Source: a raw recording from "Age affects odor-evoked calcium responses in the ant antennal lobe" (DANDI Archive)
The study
The authors image the antennal lobe of living clonal raider ants (Ooceraea biroi) and ask whether odour coding differs between young, nurse-like workers (about two weeks old) and older, forager-like workers (about two months old). Ants received five general odorants, two alarm pheromones or paraffin oil solvent, with odours at 3% or 48%.

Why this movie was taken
It is one recording of many in that collection, not chosen for what it shows, and may be uneventful. A 15-day-old worker (clonal line B; ie1-DsRed, ObirOrco-QF2, 15xQUAS-GCaMP6s) gets 3% 4-methyl-3-heptanol, an alarm pheromone, triggered from 2.4 to 7.4 s. GCaMP6s reports calcium in Orco-positive olfactory sensory axons in the glomeruli. Right antennal lobe, two-photon; up is lateral, right anterior (picture may be rotated or mirrored). Top row: mean of 4 planes 25-70 µm deep; bottom: 4 planes 85-130 µm deep; other glomeruli are missed. Left: fluorescence, contrast set per row. Right: dF/F against the first 3 volumes (dark grey none, brighter a rise, black a fall). 40 volumes, 1.21 s apart, 0-47.18 s; 0.385 µm pixels. Aligned in x and y only: depth shifts can cause flicker or mottling, bleaching slow dimming.

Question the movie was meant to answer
Does calcium in the imaged glomeruli change around the odour stimulus and, if so, where, when and for how long?

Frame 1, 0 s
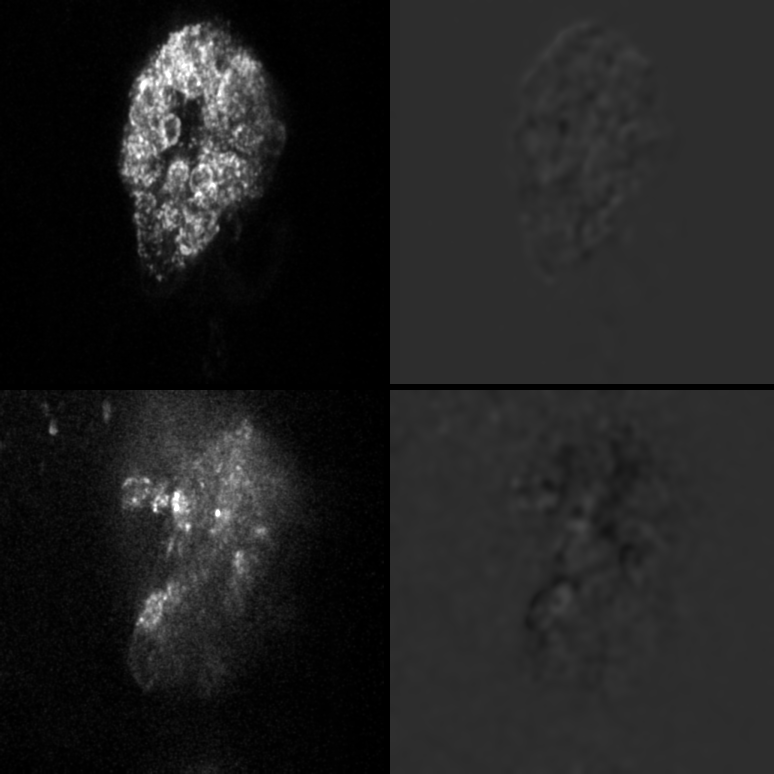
The olfactory sensory axons are at rest, about 2.4 s before the pheromone trigger. Each axon comes from an antennal neuron that, in insects generally, expresses one tuned odorant receptor alongside the co-receptor Orco. Neurons sharing a receptor converge on the same glomerulus, where they synapse onto projection neurons and local interneurons. An odour that opens the receptor channels drives spikes and calcium entry at the terminals, so GCaMP6s here reports the lobe's sensory input rather than its output. Clonal raider ants have about 500 glomeruli, and earlier work found that alarm pheromones activate only a few of them, so a response could be small and local, or lie outside the imaged planes.

Resting GCaMP6s already outlines the tightly packed glomeruli in the shallower planes. Several have a bright rim around a dimmer core, probably because sensory terminals concentrate at the periphery. Deeper, only scattered glomeruli, mostly toward the posterior side, stand out from a diffuse haze. This resting brightness reflects sensor expression and depth as well as calcium, so it does not identify active glomeruli. The dF/F is nearly flat, as expected for a volume that forms part of its own baseline; the faint paired light and dark edges in the deep planes fit slight tissue movement better than spontaneous firing.

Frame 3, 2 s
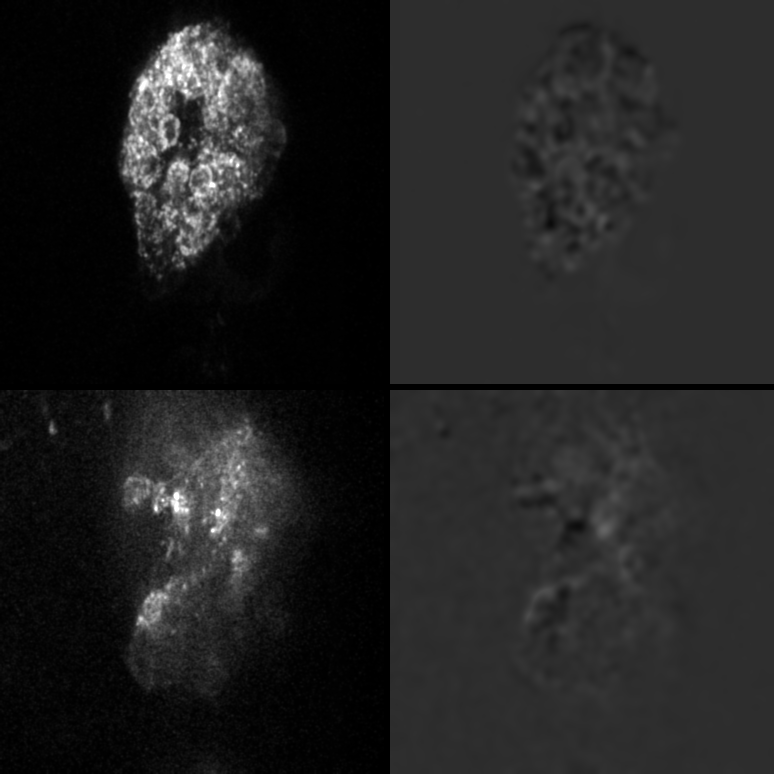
The sensory axons are still at rest as the pheromone trigger opens, with no glomerulus showing a calcium rise that can be told apart from movement. This volume begins at about the trigger time, but odour must still travel to the antenna, bind receptors and drive spikes to the terminals, so little response is expected yet.

In the deeper planes, a central patch brightens slightly beside one that dims, the posterior-medial glomerulus gains a lighter rim around a darker interior, and speckled neuropil on the anterior side looks sharper. Gains paired with losses across several structures at once suggest the lobe shifted a little in depth, perhaps through haemolymph pulsation or muscle activity, rather than selective firing. The shallow glomeruli show only fine mottling that changes from volume to volume. Because this volume is also part of the baseline, these differences mainly indicate how large a later change must be to count as odour-evoked.

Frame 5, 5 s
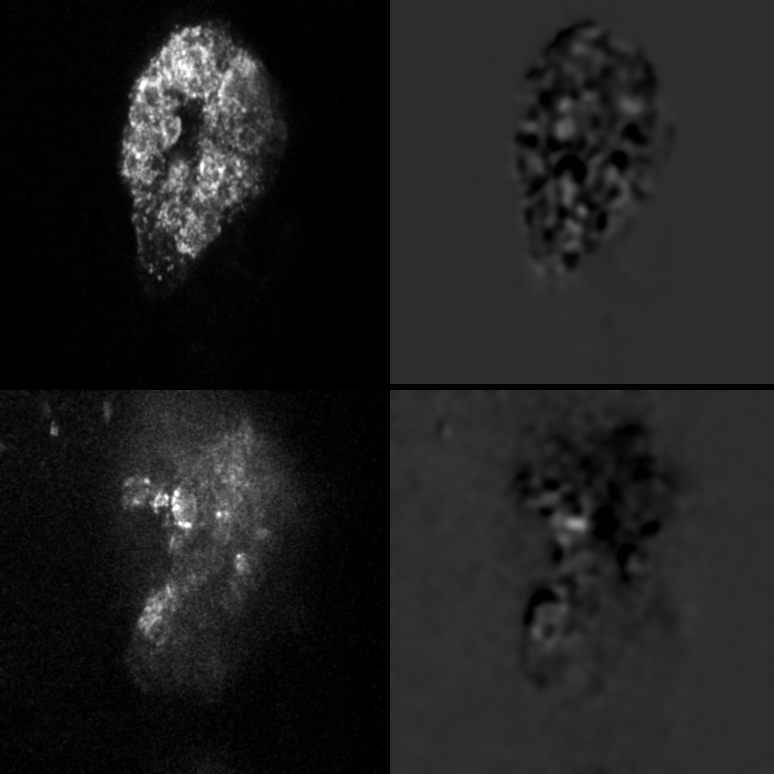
The whole antennal lobe appears to have shifted in depth about two seconds after the pheromone trigger, and this movement now masks whatever the sensory axons are doing. The first volume after the trigger stayed close to rest. The change came abruptly in the next one, with gains and deep losses side by side across both depth ranges. In the shallow planes, several central glomeruli lose their crisp rims, as if cut at a different level. Deeper, the anterolateral neuropil loses its bright specks, and the posterior-medial glomerulus dims on its posterolateral edge while its interior brightens. Odour-driven calcium entry would not rearrange anatomy like this.

The strongest gain is a small central deep patch, where a rounded, bright-rimmed glomerulus becomes clearer. It could be a real response, but the large loss beside it favours new tissue entering the plane. The timing raises the possibility that the ant moved in response to the alarm pheromone, though spontaneous muscle activity would look the same.

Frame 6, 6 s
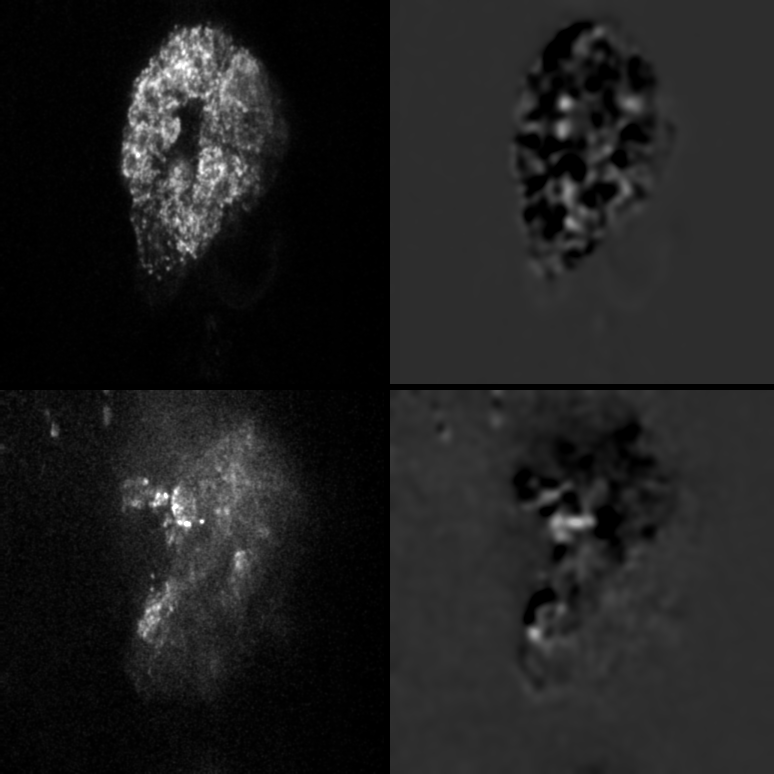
The lobe is still moving in depth, further in the same direction, so the sensory axons remain hard to read about four seconds after the pheromone trigger. Losses deepen and merge at places that had already dimmed. In the shallow planes, glomerular borders blur further and the dark glomerulus-free core extends medially, while a faint arc of other tissue appears beyond the anteromedial edge. New structure entering the planes while glomeruli disappear fits displacement, not inhibition of many receptor types at once.

The central deep gain has persisted and widened into a short band, as odour-driven calcium might. However, sharp bright specks now line the edge of the rounded glomerulus there, and the deep loss beside it remains, so movement is still the simpler explanation. The posterior-medial glomerulus likewise gains a spot on its posteromedial edge opposite its posterolateral loss. A response confined to one or two glomeruli could still be hidden; whether these gains outlast the displacement would help decide.

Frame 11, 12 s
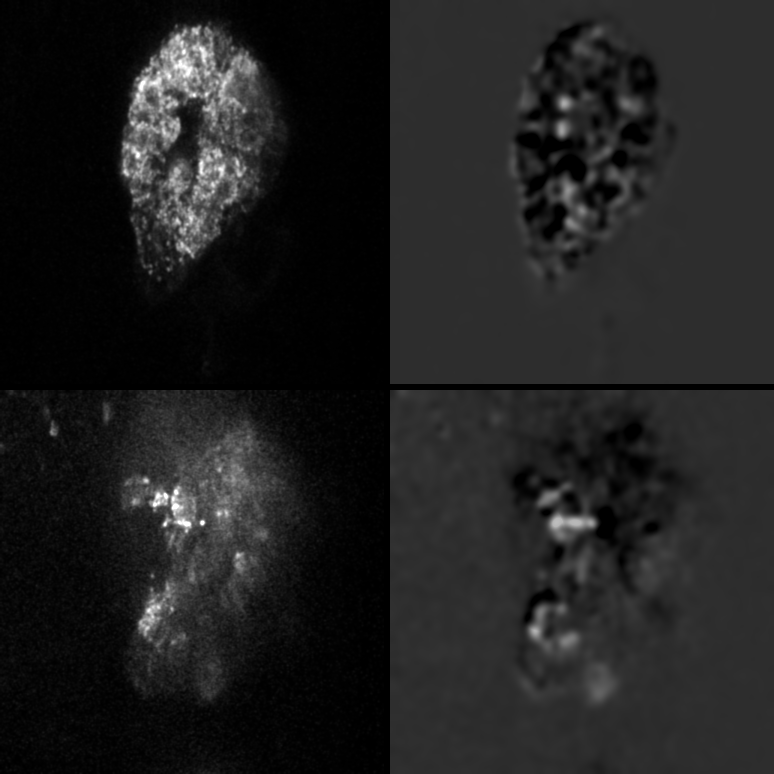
The lobe has mostly settled in its displaced position, and against that background the sensory terminals of one glomerulus begin what is probably an odour response. A soft, rounded patch at the medial edge of the deep planes was flat at 6 s, when most of the displacement was already complete. It shows by 8 s and has roughly doubled its fluorescence by 12 s. The gain fills a faint oval, about 15 by 9 µm, already outlined at rest; it has no clear paired loss and does not slide sideways. Calcium entering the terminals of one receptor class would fill a glomerulus in this way. Onset near the end of the trigger is not too late, because delivery takes time: in another young ant given this pheromone, a glomerulus at the matching site started at 6-7 s and doubled by 10 s. In an ant of another genus, projection-neuron calcium could also peak just after odour offset (PMC2841603).

Other changes still look like movement. The shallow mosaic keeps its pattern and softens only slightly, while the arc beyond the anteromedial edge fades. The central deep band stays bright beside its loss, so its endurance does not establish a response. A spot at the posterior-medial glomerulus's anteromedial edge brightens alongside the medial patch, but sharp specks emerge there, so deeper tissue may be entering.

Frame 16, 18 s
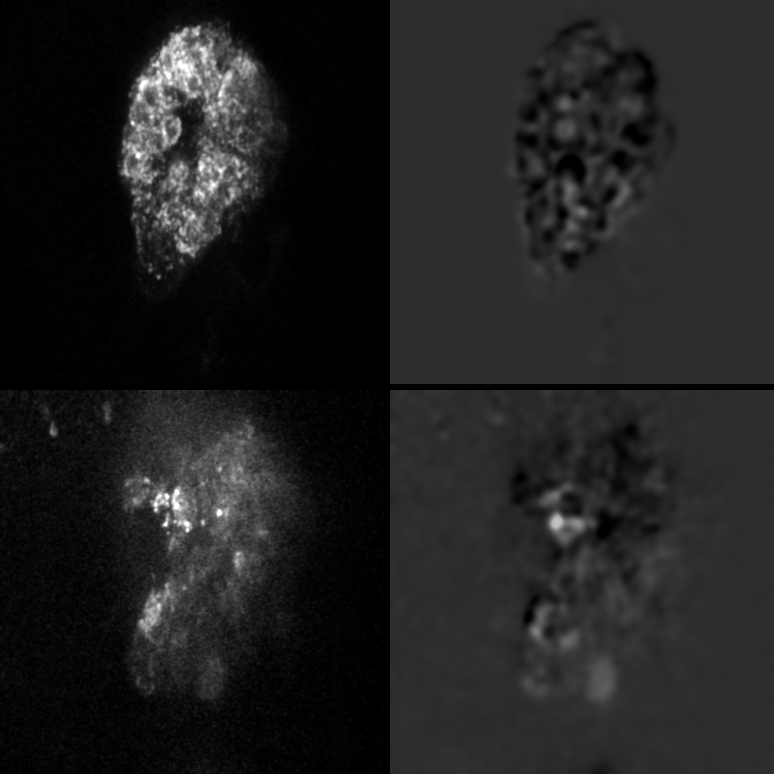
The lobe is now moving back toward its starting depth while one glomerulus at the medial edge keeps its raised calcium, so the two changes come apart. The return is gradual and clearest after 16 s. In the shallow planes, gains and losses fade together and crisp glomerular borders reappear, including a bright-rimmed glomerulus beside the dark core. Deeper, the central band contracts to a spot at its posterior end while the loss beside it shrinks. A real odour response could decay over this time too, but the paired loss would not be expected to recover in step with it. The posterior spot itself grows brighter as the band around it fades, so different tissue is probably passing through that place.

The medial glomerulus holds at about double its resting fluorescence from 13 to 18 s, more than 10 s after the trigger ended, as a smooth oval brightened from core to edge. If displacement had made it, it should shrink as the tissue returns. Lasting calcium in its sensory terminals is therefore the better reading, from lingering odour, slow adaptation or slow clearance; the movie does not say which. A rim also sharpens at the nearby posterior-medial edge, so some tissue return is mixed in.

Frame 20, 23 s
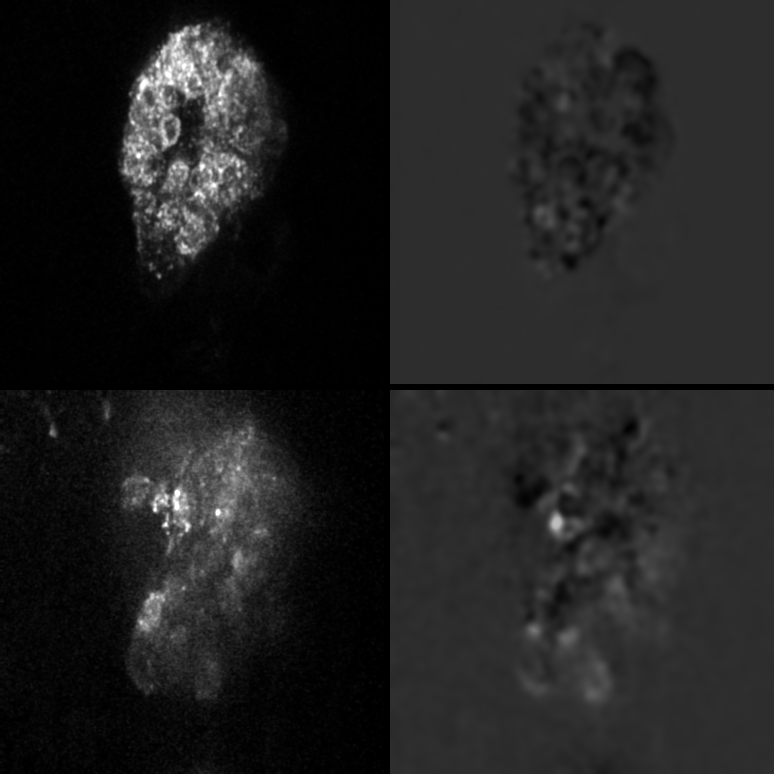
The lobe continues back toward its starting depth in small, uneven steps, and the medial glomerulus now loses calcium slowly on its own course. The shallow mosaic nearly flattens by 21 s, returns briefly at 22 s with a faint arc beyond the anteromedial edge, then flattens again as crisp glomerular rims reappear. That one-volume relapse suggests continuing tissue movement, perhaps muscular; the slight overall dimming that remains could be bleaching or incomplete return.

The medial glomerulus falls unevenly from near double its resting fluorescence to about 65-70% above rest by 23 s. At 5 s, an equal or smaller depth shift left the same site slightly dim, so displacement alone cannot account for this signal. By 23 s the patch is uneven and brightest at its medial edge, beside a curved line bordering its posterior neighbour. Displaced borders therefore probably shape its outline, on top of calcium decaying in the sensory terminals. The compact central deep spot persists about 16 s after trigger end, while losses linger nearby, so it probably marks residual misalignment.

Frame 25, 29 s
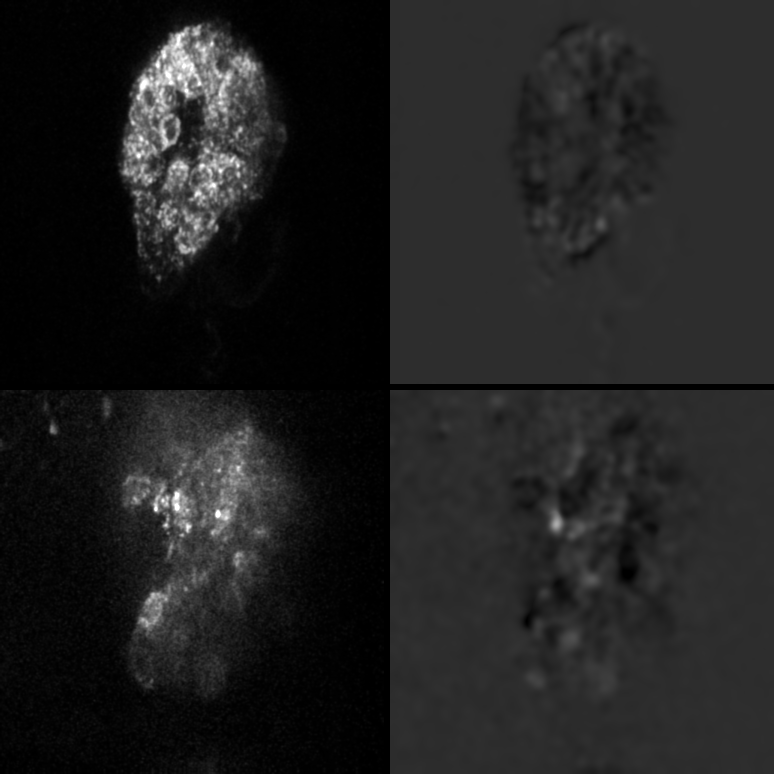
The lobe is jittering around a position close to its starting depth, while the medial glomerulus still holds calcium about 20 s after the trigger ended. It stays roughly 55-65% above rest from 24 to 28 s, although the shallow glomeruli have regained crisp rims, then drops to about 25% at 29 s. That last step is faster than the decline before it. Anterolateral specks sharpen and an anterior glomerulus shrinks from a streak to a compact spot in the same volume, so a small depth change probably adds to slowly clearing calcium.

No new rise appears elsewhere. The strong fine mottling of the shallow glomeruli at 25 s lasts a single volume, too brief and too evenly spread for selective odour input, and is nearly flat again by 29 s. The arc of tissue beyond the anteromedial edge still comes and goes, so small movements continue. The central spot is smaller but persists, and the posterior-medial glomerulus keeps a dark posterior edge: the return is incomplete, and these two sites cannot establish a pheromone response.

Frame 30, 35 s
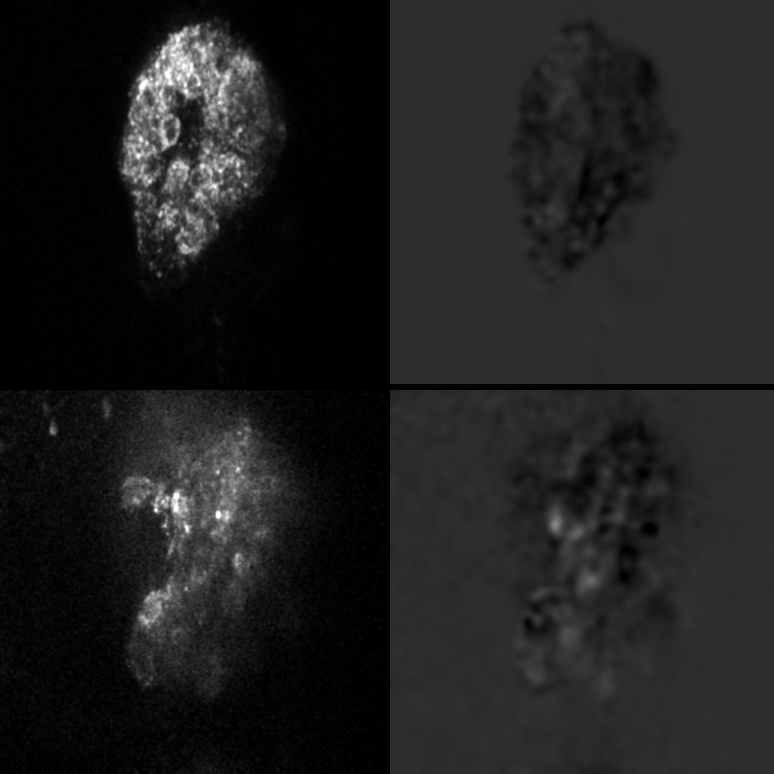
The lobe is still shifting slightly from volume to volume, and the sensory axons show no new sustained calcium rise 22 to 28 s after the trigger ended. A broad gain spreads through the deep medial neuropil at 30 s, strongest around the posterior-medial glomerulus and its neighbours, then largely subsides over the next two volumes. It crosses glomerular borders and arrives long after the odour, so a brief movement fits better than input from one receptor type. The medial glomerulus that rose after the odour does not rise with it. Its signal is unchanged at 30 s, flickers up at 31 s and falls almost to rest at 33 s, averaging about a quarter above rest. That is the tail of its slow decline with movement superimposed, rather than a second response.

By 35 s a further small shift appears. The deep anterolateral neuropil dims in a speckled pattern, the posterior-medial glomerulus acquires curled dark and light outlines, and a streak of loss crosses the anteromedial shallow glomeruli as the arc beyond them almost disappears. The central spot persists throughout, little changed until it softens slightly at 35 s. Such constancy suggests a fixed offset from the baseline depth, although very slow calcium clearance cannot be excluded. The mild shallow dimming may include bleaching.

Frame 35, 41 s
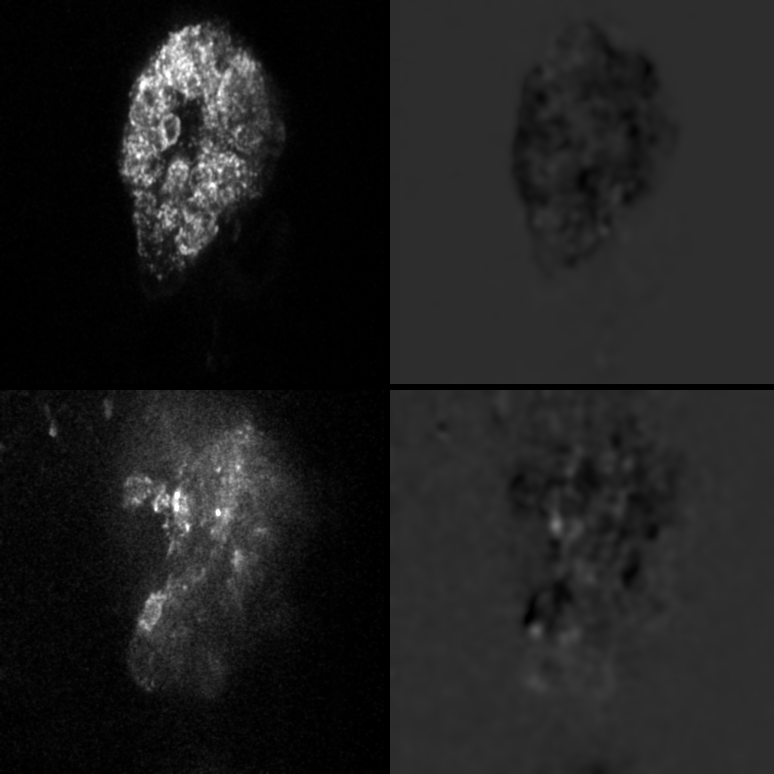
The lobe keeps making small, uneven movements, and the sensory axons show no new lasting calcium rise up to 34 s after the trigger ended. In the deep planes, the anterior losses strengthen and weaken between volumes, condensing to one dark spot at 40 s that shrinks by 41 s. Such reversals fit moving borders better than inhibition of particular receptor neurons.

The clearest trend is at the posterior-medial glomerulus, where loss spreads along its lateral side and deepens while its rim sharpens and a small gain appears at its medial edge. These opposed changes suggest a displaced glomerulus rather than altered input. Faint ring-like gains further medially look like glomerular outlines as well.

The central spot persists but has shrunk and dimmed since 35 s. Very slow calcium clearance could do this, though so could a changing depth offset. Shallow glomeruli remain crisp; by 41 s their dimming is smoother and more widespread, consistent with bleaching on top of slight misalignment.

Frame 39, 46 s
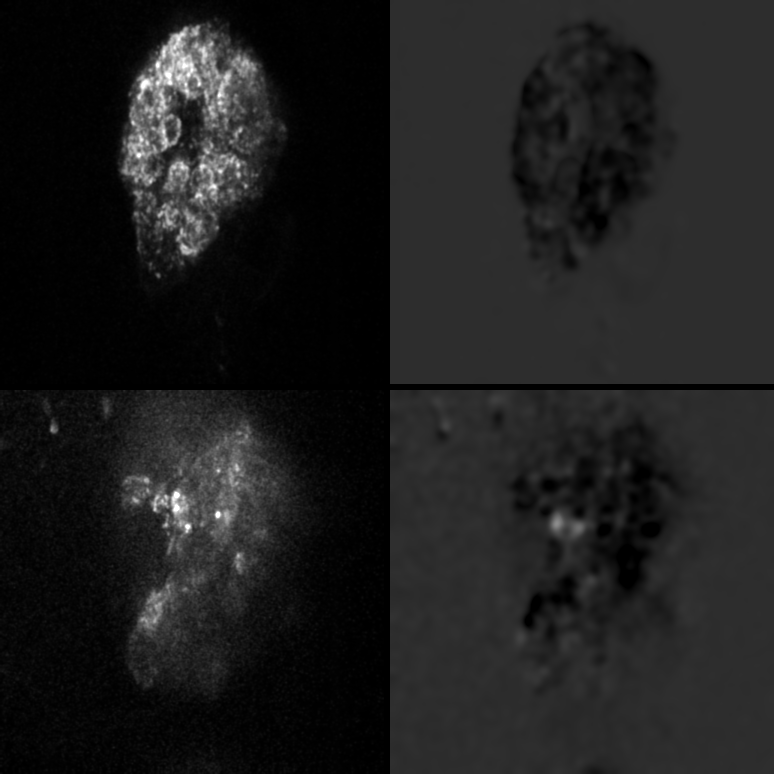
The lobe shifts again rather than settling, and the one glomerulus that probably answered the pheromone has finished its decline. The medial oval scatters around its resting level from 44 to 46 s, nearly 39 s after the trigger ended, and no other sensory axons show a separable rise. In the deep planes, the central spot gains a bright partner on its anterior side at 44 s, almost loses it at 45 s and regains it at 46 s. The anterior losses deepen, ease and deepen in the same volumes. Gains and losses that switch together within about a second fit tissue moving through the planes. The spot's rebrightening also weakens the slow calcium clearance I considered for it at 41 s, and shows that the paired pattern seen after the trigger can recur, more weakly, without odour.

The posterior-medial loss likewise broadens at 45 s, then breaks up as the medial ring-like gains fade. Shallow dimming is patchier and strongest anteromedially by 46 s, so bleaching alone cannot explain it. Further small responses may be hidden by movement or lie outside these planes.

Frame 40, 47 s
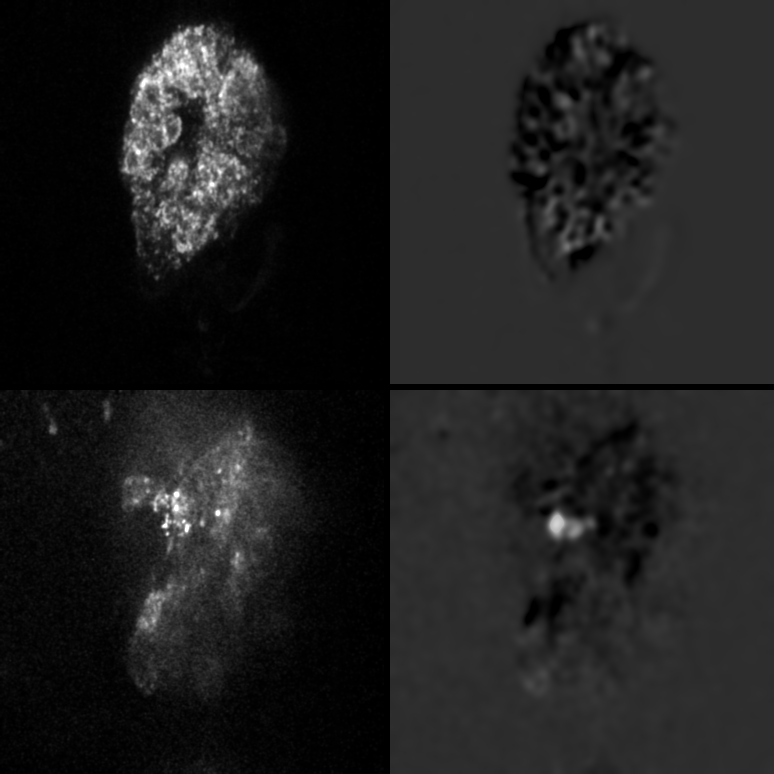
The lobe makes another abrupt movement, so the recording ends with displaced tissue, but the medial glomerulus stays at its resting calcium level. Within one volume, the broad shallow dimming breaks into a fine mosaic of gains and losses. The bright-rimmed glomerulus beside the dark core loses definition, and the arc beyond the anteromedial edge returns. Deeper, the central spot and its anterior partner brighten into a band as sharp specks spread through the fluorescence there, while the anterior losses ease.

The shallow mosaic closely repeats the single-volume jolt at 25 s and only partly resembles the larger displacement at 5-6 s. The posterior part of the central gain is now the brightest of the recording, almost 40 s after the trigger ended, so movement alone can produce that gain. This jolt, perhaps muscular, does not re-create the soft rise at the medial edge, which supports reading that earlier rise as calcium. It shows that the lobe can move without odour, but one late movement does not decide whether the first was provoked by the stimulus.

